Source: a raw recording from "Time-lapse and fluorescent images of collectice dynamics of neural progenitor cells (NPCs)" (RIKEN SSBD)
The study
The authors grow dissociated neural progenitor cells from E14 ICR mouse embryos on laminin-coated glass, with N2, bFGF and EGF, and examine how the elongated cells align and move in dense culture, around topological defects and in a thin lane. A topological defect is a point where the alignment direction is undefined: +1/2 is comet-shaped, -1/2 three-armed.

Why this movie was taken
It is one of two single-defect movies, different author-made crops of one tile scan. This one is around a -1/2 defect; the sign was inferred from measured cell orientation, and the archive's title gives the opposite sign. Two grey panels show the same field at the same time: left, phase contrast; right, H2B-mCherry, marking nuclei. Widefield; 288 frames, 5 min apart, from 0 to 23 h 55 min after imaging began; field 589 µm square, 1.15 µm per pixel. No drug or stimulus is recorded. Contrast is fixed for each panel. Whole-panel fluorescence flicker is probably from the lamp, and whole-panel phase brightening in the first hours may be optical; neither was corrected. The culture is two-dimensional, not neuroepithelium.

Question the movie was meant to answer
How do the alignment, movement and density of cells around a -1/2 defect behave over about a day?

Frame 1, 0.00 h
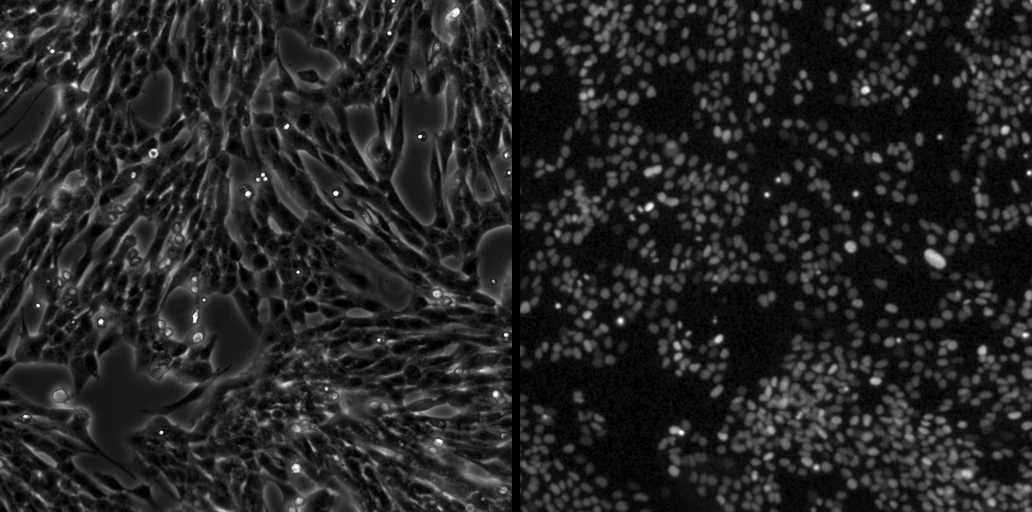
Neural progenitors from the E14 mouse brain are growing here as a crawling, dividing sheet on laminin, with bFGF and EGF to keep them proliferating. Each cell is a spindle that grips laminin, probably through integrins, and pulls itself along its long axis. Crowded neighbours line up side by side, like the molecules of a nematic liquid crystal; in other work, such progenitors move both ways along this shared axis. Where streams of different orientation meet, no single alignment is possible. The movie asks whether cells leave, pass through or collect around such a point, here a three-armed -1/2 defect.

At the start, the sheet is ordered but incomplete. Cells descending from above splay toward both lower sides, while those below and to the right lie nearly crosswise, so the three orientations meet near the middle. Bare substrate remains between bundles, with the largest opening just below and left of this junction. H2B-mCherry shows uneven crowding: nuclei are packed and overlapping beside that opening but sparse in the gaps. Rounded, refractile cells and small, bright nuclei could be dividing or dying. One unusually large nucleus may belong to a polyploid or different cell type. A single frame cannot show flow, so this unevenness is only the baseline.

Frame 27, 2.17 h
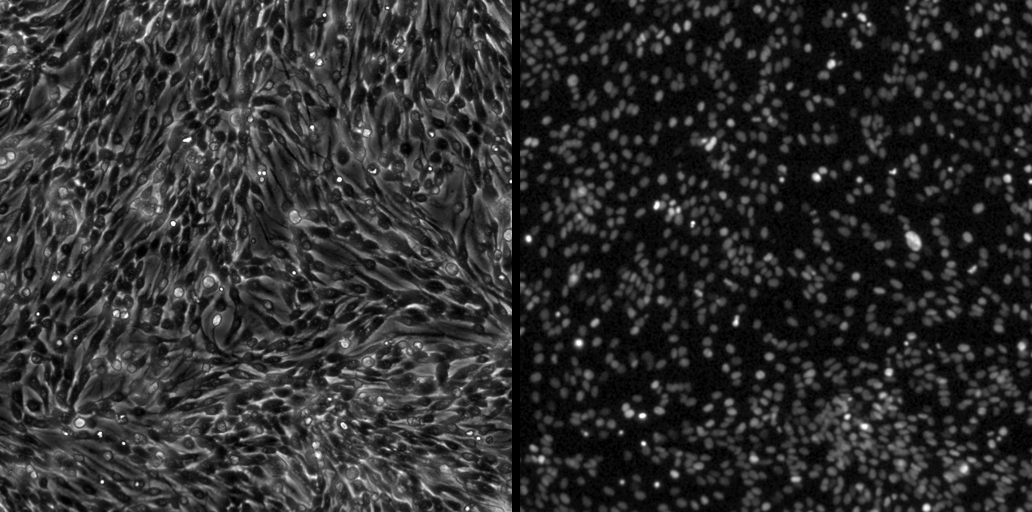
The progenitors are closing the sheet by spreading and crawling onto free laminin. The large opening beside the junction shrinks mostly between 0.33 and 1.42 h, and only a small pocket near the junction remains afterwards. H2B-mCherry nuclei enter formerly empty areas while the packed patch loosens, so the optical brightening cannot explain the closure. Cells also lengthen from compact, polygonal shapes into slender spindles. Probably Rac-driven protrusion extends the edges as contractility relaxes; some openings may have been retraction after handling, but no such disturbance is recorded.

Division contributes little at this speed: the count of nuclei stays near 1,100 while the openings fill. Mitoses do occur beside the opening, where one cell rounds up by 0.33 h, cleaves at 0.67 h and leaves a close pair by 0.75 h. The three-way orientation survives and becomes clearer as neighbours align. Around the junction, nuclei nearly catch up with the field average, about 30 against 33 per 10,000 µm² within 80 µm, while the area below and to its right stays denser. At this stage the defect core is therefore hardly depleted, and what unevenness remains inherits the starting gap and patch.

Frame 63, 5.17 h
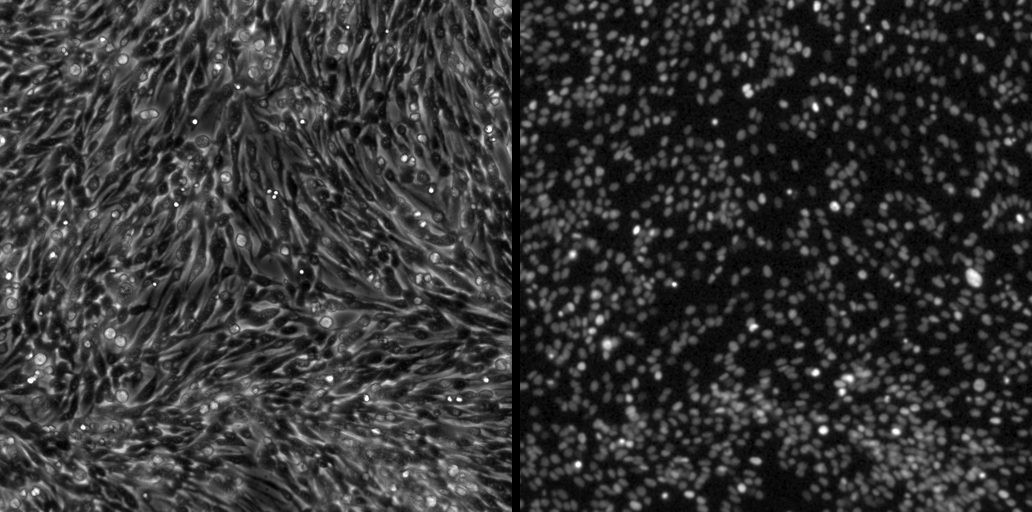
The sheet is now confluent enough that cells mostly slide past aligned neighbours instead of filling space. As the last pocket closes, the meeting point of the three orientations shifts roughly 40–50 µm upward by about 4 h and then settles. Cells around it become slimmer and more parallel, probably through steric contact and traction along their long axes. Below it, the crosswise cells begin a shared leftward drift along their own axis, though many still move the other way. The unusually large nucleus serves as a tracer: it barely moves until about 3.17 h, then travels roughly 80 µm in two hours along the right-hand stream, away from the junction. That shows fast gliding along the local axis, but one unusual cell cannot establish net outflow.

Progenitors still divide: just above and left of the junction a cell rounds up at 4.58–4.67 h, furrows at 4.75 h and has separated into two daughters by 4.83 h. A small, smooth, nucleus-poor patch is visible at the junction at 4.17–4.67 h, either thin lamella or bare laminin. H2B-mCherry remains sparser there than in the crowded lower region, consistent with cells leaving, though the initial unevenness could still explain it.

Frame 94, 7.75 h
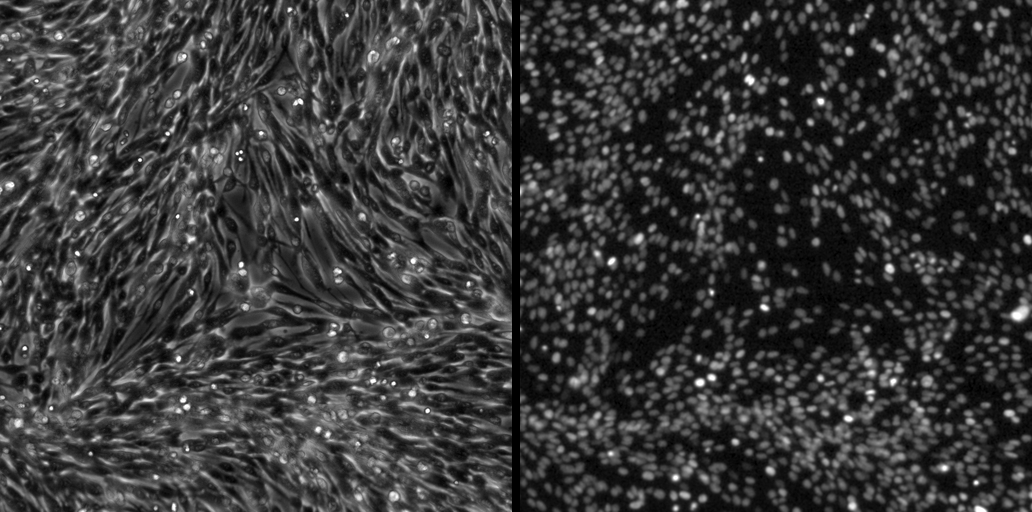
The progenitors are sorting into sharper streams, and the centre of the -1/2 defect is thinning. H2B-mCherry nuclei become sparser at and just above the junction, most clearly from 6.92 h, falling within 80 µm of it from about 30 to 24 per 10,000 µm² while the whole field rises from 37 to 40. Because this thinning follows closure of the original gap, it strengthens the case for net outflow along the arms, although local differences in division or loss remain possible. The arms are also moving: nuclei in the right arm glide outward at about 13 µm/h on average, and the lower band, now extending leftward, drifts left at about 10 µm/h.

The remaining cells above the junction look broad and thin, probably spreading to cover the vacated laminin. Below and left, short polygonal cells become a wedge of slender, parallel spindles between 6.50 and 7.75 h, as neighbours probably steer one another by contact. With this, the comet-shaped +1/2 defect that had sat about 200 µm to the lower left of the junction shifts toward the field edge, leaving the -1/2 defect alone in view.

The large nucleus travels another 65–70 µm along the right arm at about the same 40 µm/h as before, reaches the field edge by 6.83 h and lingers there. A refractile cluster at the junction by 7.75 h could be dividing or dying cells.

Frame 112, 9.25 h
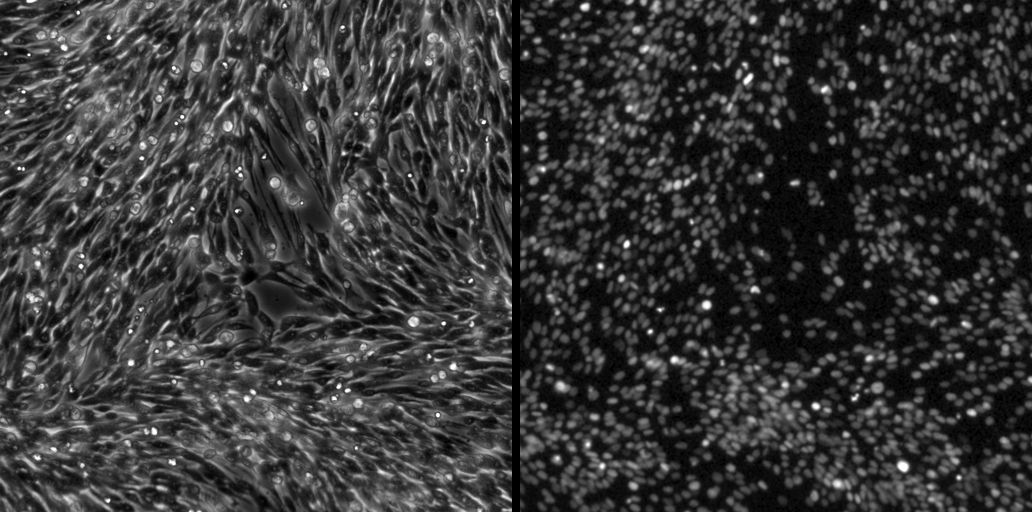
The progenitors keep the -1/2 core empty while its surroundings grow more crowded. H2B-mCherry nuclei now leave a sharper corridor from above the junction down to it, flanked by dense left and right streams. Within 80 µm of the core there are only about 23 nuclei per 10,000 µm², little over half the field average of 41. Since about 6 h, nuclei at that distance have drifted outward at roughly 4–5 µm/h on average, more than around nearly all other points in the sheet, so cells do leave the core in this period. About 100 µm below the junction, nuclei pack and overlap more tightly by 9.00–9.25 h. The cells there are streaming leftward along their crosswise axis at 10–20 µm/h, so this crowding more likely arises within that stream than from cells leaving the core. Local proliferation could also contribute.

At the junction, a smooth patch is visible by 8.25–8.50 h, changes shape, and is about 70 µm wide at 9.25 h, bordered by dark, angular cells. Probably cells pulling along different arms stretch the sheet until only thin lamella, or bare laminin, remains. Its fluctuation suggests repeated stretching and re-covering.

Not all space empties: nuclei fill the sparse wedge below and left, so thinning becomes more confined. The large nucleus leaves the field by 8.50 h.

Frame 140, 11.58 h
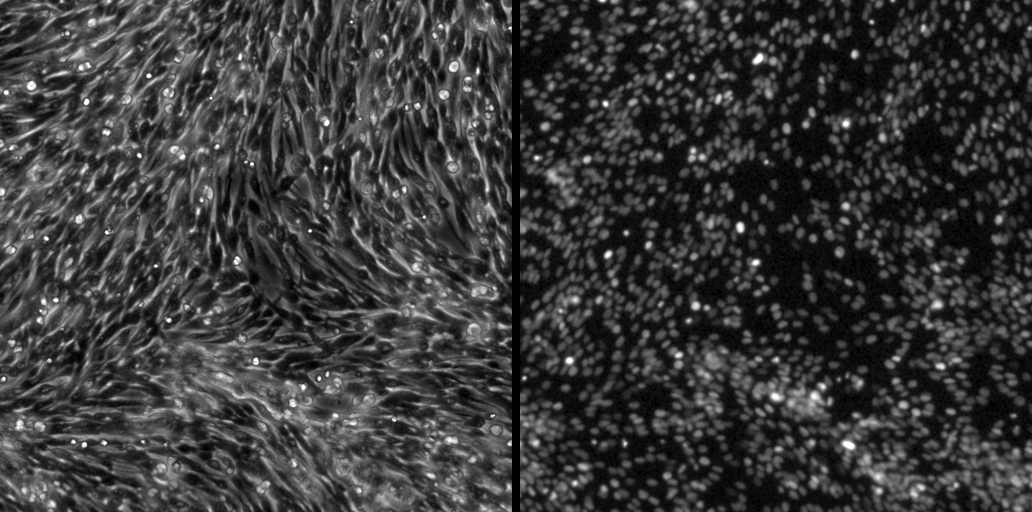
The progenitors are re-covering and refilling the thinned core while their crowd below it condenses into a ridge. The smooth patch at the junction persists to 10.00 h, then mostly disappears by 10.42 h beneath slender, dark cells. H2B-mCherry nuclei also scatter into the empty corridor above it, and within 80 µm of the junction they rise from about 23 to 30 per 10,000 µm², though the core remains sparser than either flank. The radial drift reverses, with nuclei around the core now moving inward at roughly 3–4 µm/h. Emptying is therefore not a steady trend: inward crawling can offset earlier loss from the core.

Below the junction, nuclei gather into a narrower diagonal band running toward the lower right, with sparser areas opening beneath it. By 11.17–11.58 h many nuclei there overlap and blur, and the cells look hazy in phase contrast, so they are probably climbing over one another into a second layer. Cells around the ridge now lie more obliquely, suggesting that sideways compression bends and buckles the crosswise stream. The cells to its right stream leftward at over 10 µm/h toward slower cells beneath the ridge, so convergence within the stream probably narrows it. With drift near the core directed inward, the core is unlikely to be its source.

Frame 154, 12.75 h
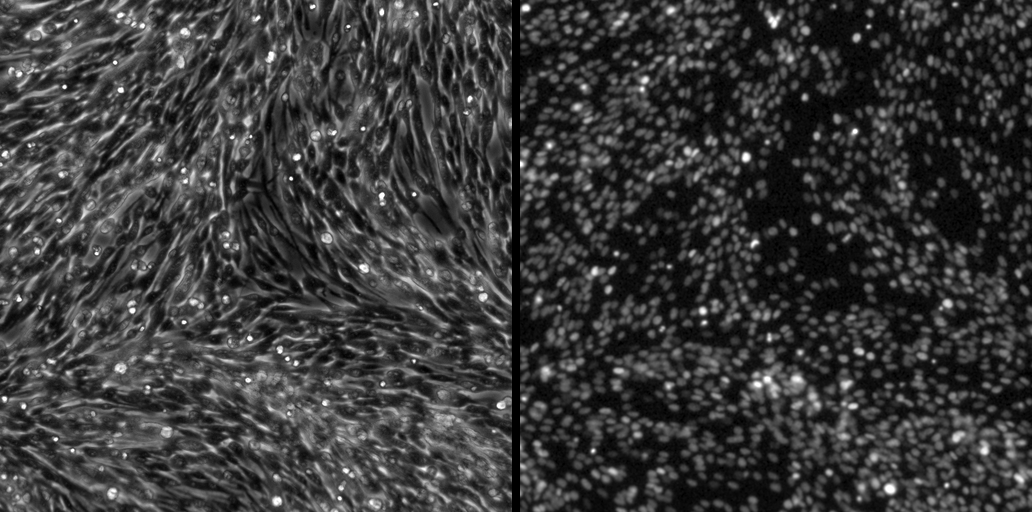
The progenitors shift the thin zone upward while the ridge below the junction spreads back out. Around the junction itself nuclei keep returning, to about 35 per 10,000 µm² within 80 µm, so the lower core is less depleted than at any time since the thinning began. From about 12.3 h, however, H2B-mCherry nuclei leave a sharper corridor above the junction and a void beside it, where a dark, branched cell spans broad, smooth neighbours, probably spread under tension. Emptying thus resumes above the junction before the refilling below it has ended.

Below, nuclei that formed a diagonal ridge loosen into a broader, crosswise layer, and the sparse areas beneath fill. Only a small overlapping clump remains, so the condensation in the last note was largely transient. Cells probably slide along their neighbours to relieve the compression, lying more crosswise as they do.

Thinning is not unique to the defect: a gap also enlarges in the right stream, and sparse areas appear in the left stream. There, a small smooth opening at 12.17 h is covered by 12.58 h, showing how quickly neighbours close breaks. Persistent recurrence at the core, rather than any single gap, is therefore the better evidence for a defect effect.

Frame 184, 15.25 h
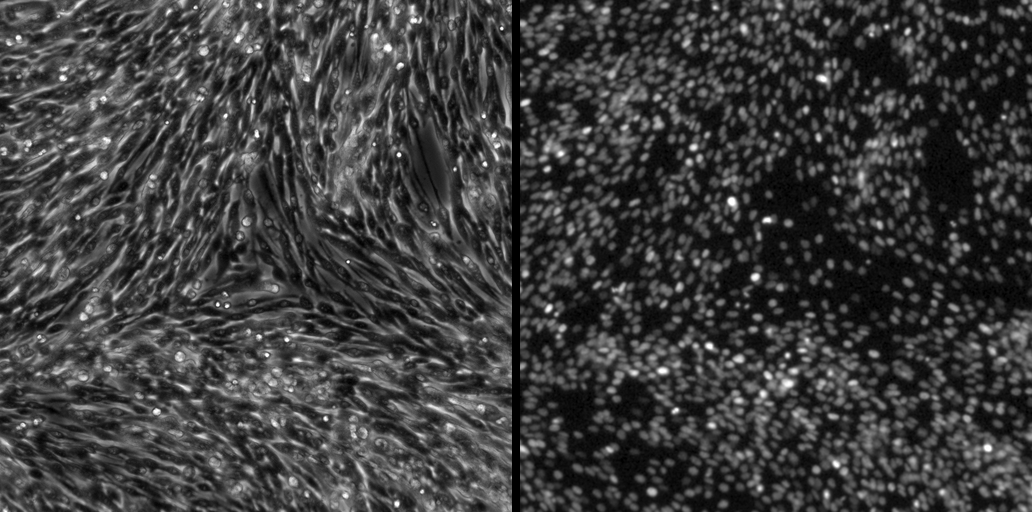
The progenitors thin the -1/2 core again, and the low-density zone spreads into the right arm. Within 80 µm of the junction nuclei fall from about 35 to 29 per 10,000 µm², and nuclei around it drift outward at about 5 µm/h. Coming after an inward phase, this supports alternating emptying and refilling. H2B-mCherry nuclei stay sparse just above and to the right of the junction throughout, while cells refill the upper corridor and the sparse patches in the left stream. The right arm glides outward at about 18 µm/h and the crosswise cells below stream left at 15–20 µm/h, so neighbouring streams shear past one another around the core.

As nuclei thin out in the right arm, cells next to the core are already long, and the short, polygonal cells farther out become long, parallel spindles by 14.83–15.25 h, probably because looser packing and traction let them elongate. At 15.25 h, cells bend around a small, smooth triangular patch at the junction, outlining the three-armed geometry.

Crowding returns nearby: the band below stays dense, and from 14.42 h cells between the core and the right-stream gap become hazy and their nuclei overlap, suggesting piling up. That gap opens by 15.25 h into a nucleus-free strip roughly 90 µm long, crossed by fine processes, so strong thinning still is not exclusive to the core.

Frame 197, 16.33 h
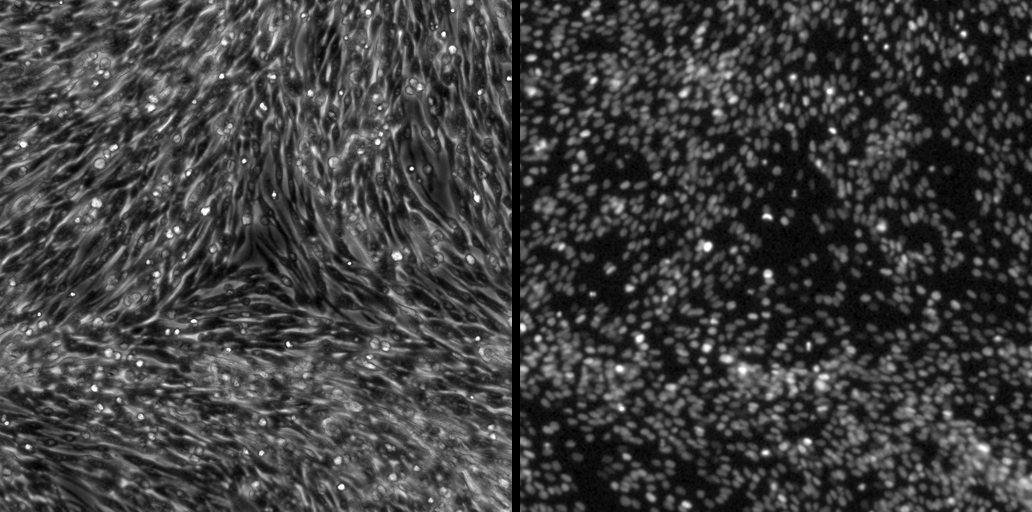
The progenitors re-cover the lower part of the core with aligned cells, while its upper part stays thin. The smooth triangle at the junction persists to about 15.83 h. By 16.00–16.33 h slender cells arch across its place, and the three orientations now meet slightly higher, within broad, smooth cells. The -1/2 geometry therefore survives as its core drifts, probably because the crosswise cells extend and realign into the opening. H2B-mCherry remains sparse above and right of the junction, but nuclei return to part of the right arm, so the low-density zone contracts.

Movement near the core is uneven. One bright nucleus travels roughly 60 µm down the left side, away from the upper core, while two others near the junction barely move. They may be dying or weakly motile cells, so they do not measure net flow.

The right-stream gap is largely bridged by 16.33 h, and overlapping nuclei beside it loosen. The band below stays crowded, and nuclei concentrate farther to its lower right. The thin core thus outlasts that gap, supporting a defect-associated effect.

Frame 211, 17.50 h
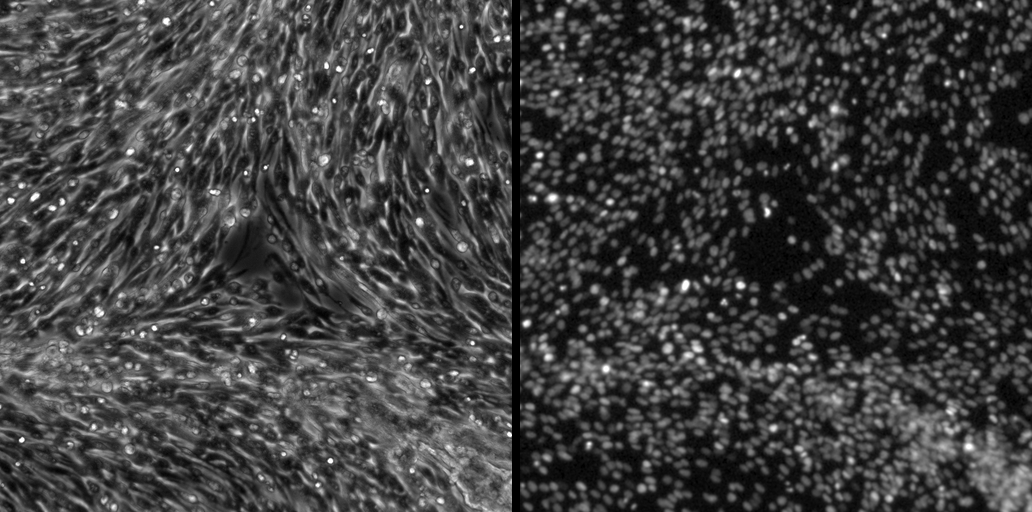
The progenitors reopen the -1/2 core within about an hour, so the re-covering seen at 16.33 h was brief. A smooth patch reappears at the junction by 16.75 h and widens to roughly 60 µm by 17.50 h, bounded by cells aligned with the arms. Thin dark lines cross it, probably fine processes or folds in a stretched lamella. H2B-mCherry nuclei withdraw into a compact void there, while others refill the corridor above.

The bright nucleus left of the core moves another 45–50 µm down that side. One of the two I called nearly stationary now shifts about 30 µm along the lower-left arm, so it is not simply immobile; the other stays put.

The right-stream gap closes, but the core void persists. At the far lower right, nuclei crowd and blur, and the cells become rough-textured with a sharp border by 17.33–17.50 h, probably a raised, multilayered mound; partial detachment is also possible. Its distance from the core prevents attributing it to defect outflow.

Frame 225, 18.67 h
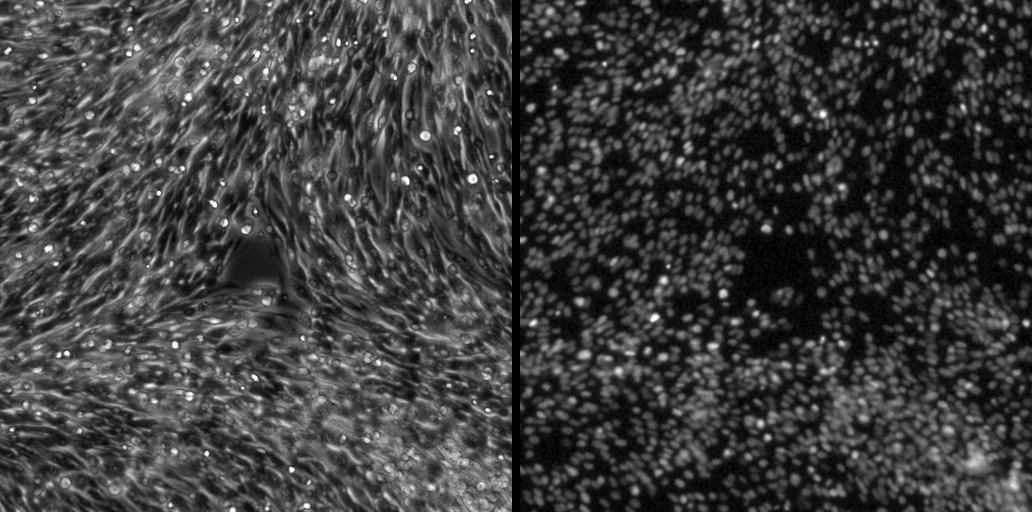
The progenitors now hold the -1/2 core open as a clean-edged hole. By 17.92 h the dark lines crossing it have mostly gone, and from 18.25 h a sharp, bright rim runs along its lower side, where cells lie straight and crosswise. It stays roughly 60–70 µm wide, about 2,600 µm², without H2B-mCherry nuclei, so bare laminin now seems likelier than stretched lamella, though phase contrast could miss a very thin sheet. Probably edge cells pull along the rim rather than across it, slowing re-covering.

The void becomes more compact as cells cover a smooth strip in the right arm after 18.08 h. Nuclei crowd above and right of the core at 17.92–18.08 h, then spread out. Left of the core, a bright nucleus moves about 50 µm down and outward. Another at the hole's upper tip shifts some 20 µm inward, but it belongs to a rounded, refractile cell and becomes irregular and compact, so it may be dying and says little about crawling.

The far lower-right mound keeps a sharp border until about 18.1 h and loses it by 18.67 h, but its nuclei remain blurred and overlapping, favouring a flattening multilayer over continuing detachment.

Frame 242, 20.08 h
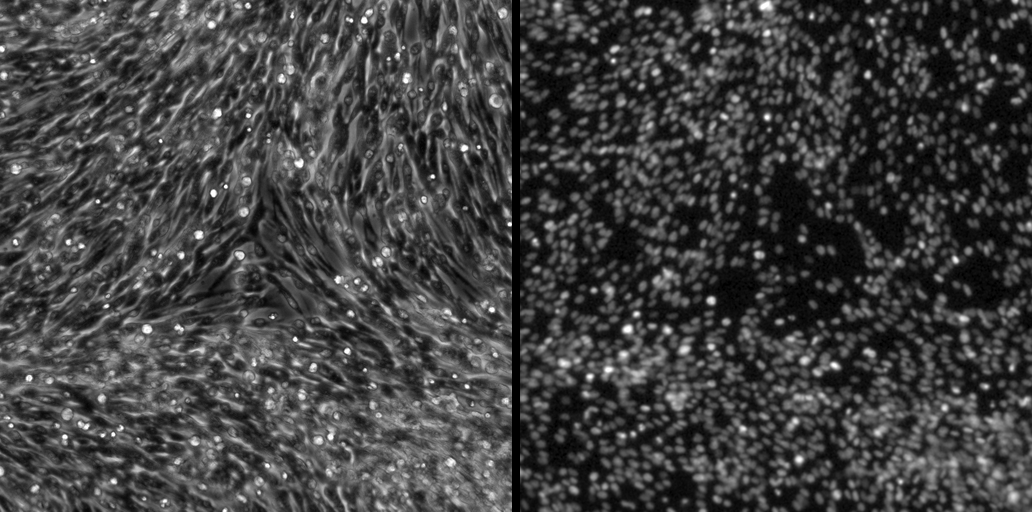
The progenitors close the hole at the -1/2 core, but by stretching thinly over it rather than repopulating it. The straight rim breaks up by 19.17 h as cells from below extend inward, so the barrier I suggested was short-lived. On that side a refractile mass rounds prominently at 19.33 h, then flattens into a broad, ringed outline by 19.83 h while neighbours close in. Its H2B-mCherry signal is an irregular mass of several lobes, about 25 µm across, which neither condenses into a mitotic plate nor separates into two daughters. It is therefore probably a multinucleate cell, or a tight clump of cells, that detached briefly and re-spread.

By 20.08 h slender cells converge from all three sides, with only small smooth patches between them. A few H2B-mCherry nuclei occupy the centre, yet nucleus-poor areas persist above it, to its right and at its lower left. Cell cover therefore recovers faster than nuclear density, which supports a persistently thin core despite repeated closure. The bright nucleus that had been descending left of the core slows and stops from about 19.25 h, roughly 170–180 µm from the junction.

In the far lower-right mound, blurred nuclei become more distinct though still crowded, consistent with the multilayer flattening.

